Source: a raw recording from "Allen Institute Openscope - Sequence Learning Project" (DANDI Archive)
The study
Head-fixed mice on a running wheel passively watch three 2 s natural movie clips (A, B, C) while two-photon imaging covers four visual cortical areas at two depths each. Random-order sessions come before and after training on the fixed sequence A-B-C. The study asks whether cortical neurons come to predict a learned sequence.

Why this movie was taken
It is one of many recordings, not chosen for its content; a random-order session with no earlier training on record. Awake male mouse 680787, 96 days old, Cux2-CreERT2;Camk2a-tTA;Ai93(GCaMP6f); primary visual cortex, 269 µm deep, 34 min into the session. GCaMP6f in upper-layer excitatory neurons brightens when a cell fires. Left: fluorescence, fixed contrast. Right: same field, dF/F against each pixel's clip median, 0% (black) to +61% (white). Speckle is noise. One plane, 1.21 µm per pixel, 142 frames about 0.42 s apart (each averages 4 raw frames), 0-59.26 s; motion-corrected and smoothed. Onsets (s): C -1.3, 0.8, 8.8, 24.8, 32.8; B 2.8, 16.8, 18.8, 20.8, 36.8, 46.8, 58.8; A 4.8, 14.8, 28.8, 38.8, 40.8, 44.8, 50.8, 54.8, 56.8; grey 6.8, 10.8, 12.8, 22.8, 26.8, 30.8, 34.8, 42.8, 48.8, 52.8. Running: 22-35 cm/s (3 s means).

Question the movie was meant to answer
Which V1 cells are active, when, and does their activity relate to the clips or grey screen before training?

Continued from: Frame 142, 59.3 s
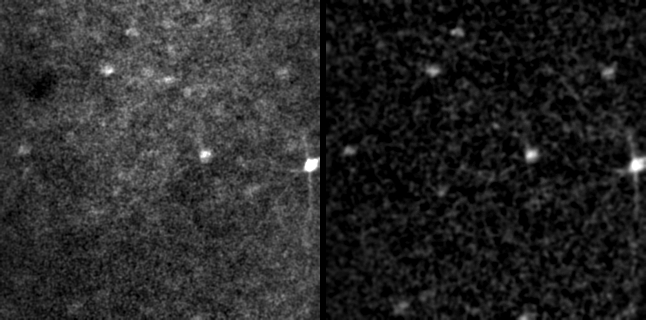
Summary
Layer 2/3 of V1 worked as a sparse, shifting ensemble: visual, recurrent and state inputs converge, inhibition probably keeps most cells quiet, and a few fire bursts that GCaMP6f reports for about a second. Three strongly active cells at 0.0 s gave way to other sets, usually only a few cells at a time.

Within clips, cells took turns at repeatable moments. A far-left neuron fired 1.3-1.6 s into all nine As, weakly in some; a lower-right neuron fired 1.4-1.8 s into five of six complete Bs (all but the first); a lower-central neuron fired in the first 0.5 s of five As. The right-edge neuron burst in B at 17.2, 37.8 and 59.3 s. Firing also continued without images: two central neurons burst together in grey at 12.6-13.0, 28.2 and around 31-33 s.

Neuropil signal was lower on average in grey than in any clip and followed each clip in its own way: an early peak then decline in most As, a rise to about 1.1-1.4 s in B. It also climbed in some late greys, most before 50.9 s. That suggests visual drive added to internal state.

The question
Largely answered for this minute. The movie shows which cells were active and when, and activity relates clearly to the stimuli before training: the pattern across cells in one presentation, matched to the average of the others, identifies clip or grey in 25 of 29 cases (about 26% correct when labels are shuffled) and the clip in 17 of 19 (about 34%). The far-left late-A and lower-right late-B neurons, and a weak upper-central neuron firing early in all five Cs, stay significant after correcting for all sites tested. Right-edge bursts in B (strong in three of seven), lower-central firing early in A (also once in B) and bursts after grey onset do not. Some strong cells are unselective: the upper-left neuron fired in A and B, and the top-right neuron in grey and in C at 0.0 s. The B neuropil profile recurs in two recordings from stationary mice, so running is not needed for it; the rise is uneven across the field, which argues against stray screen light. Few repeats, one minute of fast running and 0.4 s frames limit timing and generality. Nothing here can test sequence prediction.

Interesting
1. A few neurons mark fixed moments of a clip, 1.3-1.6 s into A and 1.4-1.8 s into B. Feature tuning is the simplest cause. In the same field six days later, with the mouse still, the early-C site again preferred early C but the A and B sites did not clearly respond; drift, training, imaging depth or running could explain that. Confidence is high for the timing here, low for the change. Test with all repeats, registered cells, and running matched between sessions.

2. Two upper-right neurons, about 75 µm apart, fired 0.4-0.7 s into grey. One burst after A or B at 31.5, 43.3, 49.2 and 53.4 s but in none of the first five greys; the other fired weakly after all three C-to-grey switches (11.3, 27.3, 35.3 s) and after A at 31.5 s. They could be offset responses that depend on the preceding clip. Neither survives correction, so confidence is low. Test with all grey onsets, shuffled onset times and luminance-matched blanks.

3. The right-edge neuron stays bright in raw fluorescence, and its bursts light processes extending from the soma, clearly at 17.2 and 59.3 s; the same cell and dendrites are bright six days later. Strong expression or sustained firing, with back-propagating spikes filling dendrites, could explain this; unhealthy calcium handling is another possibility. Confidence is high for dendritic signal, low for cause. Test with a z-stack and targeted recording.

